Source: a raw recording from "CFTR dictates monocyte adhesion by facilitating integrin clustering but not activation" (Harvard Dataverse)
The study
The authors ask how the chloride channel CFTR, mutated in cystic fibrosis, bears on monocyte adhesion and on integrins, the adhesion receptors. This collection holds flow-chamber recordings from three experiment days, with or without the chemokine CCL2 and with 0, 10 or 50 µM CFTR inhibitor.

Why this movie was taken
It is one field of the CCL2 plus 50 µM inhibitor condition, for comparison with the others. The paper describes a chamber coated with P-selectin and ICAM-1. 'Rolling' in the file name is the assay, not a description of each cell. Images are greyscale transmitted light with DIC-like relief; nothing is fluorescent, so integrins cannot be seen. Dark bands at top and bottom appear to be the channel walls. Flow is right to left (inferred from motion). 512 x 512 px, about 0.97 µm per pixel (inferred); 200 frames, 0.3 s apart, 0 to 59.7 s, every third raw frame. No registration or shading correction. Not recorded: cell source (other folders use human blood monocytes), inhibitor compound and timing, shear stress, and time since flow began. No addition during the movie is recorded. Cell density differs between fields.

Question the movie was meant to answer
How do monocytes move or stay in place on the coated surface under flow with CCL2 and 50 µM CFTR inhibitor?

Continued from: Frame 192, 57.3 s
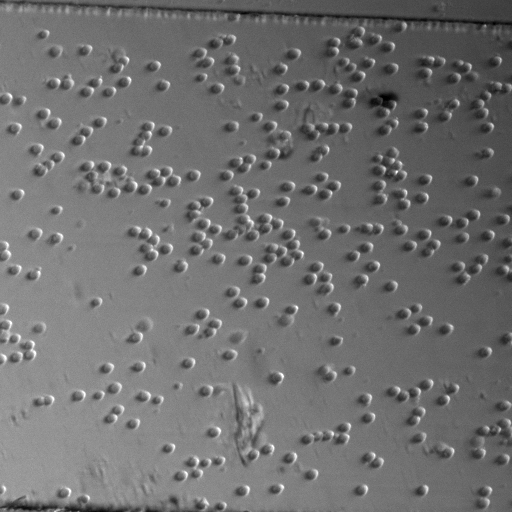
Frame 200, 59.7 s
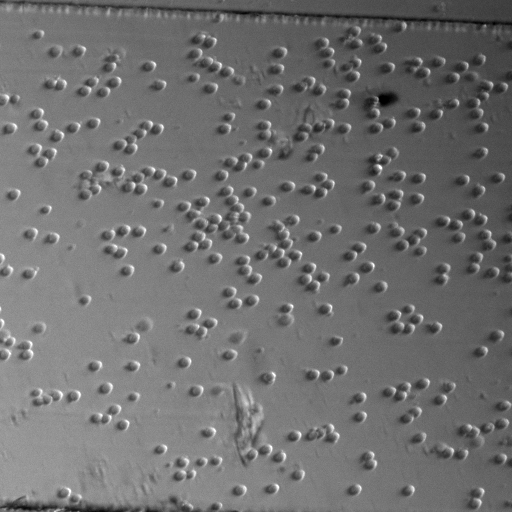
The monocyte groups end the recording still cycling between weak tethering and release. Upstream of mid-channel, the short row that had just braked behind a single roller lets go: after 57.3 s two of its cells jump roughly 50–60 µm in 0.6 s, pass that roller, slow among cells ahead and pile up by 59.4 s, while one stays behind. The roller keeps to about 3 µm/s, so its own P-selectin bonds probably hold better. The three cells captured farther downstream behave differently: they only creep through 59.7 s, so partial capture can outlast several seconds. Elsewhere a row hardly moves until 58.2 s, then jumps about 25 µm in 0.3 s into a slow column, and the merged cluster heaps up. Upstream, the group of about eight piles up after 58.8 s with little advance; any later release falls outside the movie.

Most singles still roll at 1–5 µm/s, while several scattered cells remain fixed, mostly round, one clearly flattened. Across one minute, CCL2 with inhibitor leaves rolling dominant; only a few isolated rollers come to rest, and the still fraction does not rise. Weak integrin activation or clustering would fit, but attributing this to CFTR requires the other conditions.

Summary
Monocytes at this coated wall balance fluid drag against adhesion. P-selectin–PSGL-1 bonds, which break and reform quickly, probably support the rolling, while integrin–ICAM-1 bonds could hold the cells that do not move; the movie shows motion, not receptors. From 0 to 59.7 s most single monocytes creep downstream at about 1–6 µm/s, with a median near 2 µm/s that does not change. Groups instead alternate between slow rolling and fast release. They often pile up, surge at tens to over 100 µm/s, then brake and flatten, as at 18–21 s, 24–27 s and 41–45 s. The largest aggregate, about twenty cells, enters mid-channel by 33.3 s, is slowed by rollers, smears at 38.4 s and is gone at 38.7 s. Flattening probably engages more cells with the wall, whereas piling loads a few basal bonds. About twenty cells stay fixed, among them the upper-wall pair, which holds for the whole minute. A few rollers slow to a near-standstill over 10–20 s: one near the lower wall by about 24 s, one near the upper wall by about 42 s, one below mid-channel after about 14 s. Another, nearly still until about 39 s, resumes rolling. The share of still cells does not rise.

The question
With CCL2 and 50 µM inhibitor, most monocytes in this field roll slowly, aggregates move intermittently, a small minority stays in place and a few rollers come to rest. The movie answers this descriptive question clearly for the one field and minute. It cannot say whether CFTR inhibition prevents CCL2-triggered arrest. Objects slower than 0.3 µm/s (including some surface debris) are about 14% here, but 25–32% in another field of the same condition, 15–20% in one field without CCL2 or inhibitor and 5–7% in one with inhibitor alone, so fields differ as much as conditions do. The result would fit weak integrin activation, or weak clustering with normal activation, as reported for cystic fibrosis monocytes (PMC13685610); weak CCL2 signalling, sparse ICAM-1, high shear or an off-target drug effect would fit too. Halts also need not report CCL2, because PSGL-1 ligation alone can strengthen β2-integrin adhesion to ICAM-1 in a leukocyte line (PMC3849276), and a few rollers stop in the field without CCL2 as well. Counts from many fields, including CCL2 without inhibitor, are needed.

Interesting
First, piling often precedes release and flattening often precedes braking. Cluster shape may set the drag carried per wall bond. I am fairly confident of the association but not the cause, since some piles stay slow or unpack in place. Tracking cluster shape at full frame rate, with platelet staining and P-selectin or PSGL-1 blockade, would test it.

Second, most fixed cells predate the recording, and the upper-wall pair, a mid-channel cell and one near the lower wall withstand passing or colliding clumps. The few rollers that halt do so gradually, two of them beside a side wall, where flow may be slower. They could be a more CCL2-responsive subset, sit on denser ICAM-1 or feel less shear. Confidence is high for persistence, low for cause. Integrin-activation antibodies, subset markers and coating imaging would separate these.

Third, a fixed cell below mid-channel, uncovered when a clump leaves at about 1.5 s, loses about a third of its relief and broadens slightly over the minute, while a neighbouring round fixed cell keeps its relief. This looks like spreading after arrest, so at least one cell goes beyond simple sticking. Several low-relief discs present from the start could be cells that spread earlier, or out-of-focus material. Confidence is moderate for the flattening and low for the discs' identity; focal stacks, membrane dye and reflection-contrast imaging would tell.

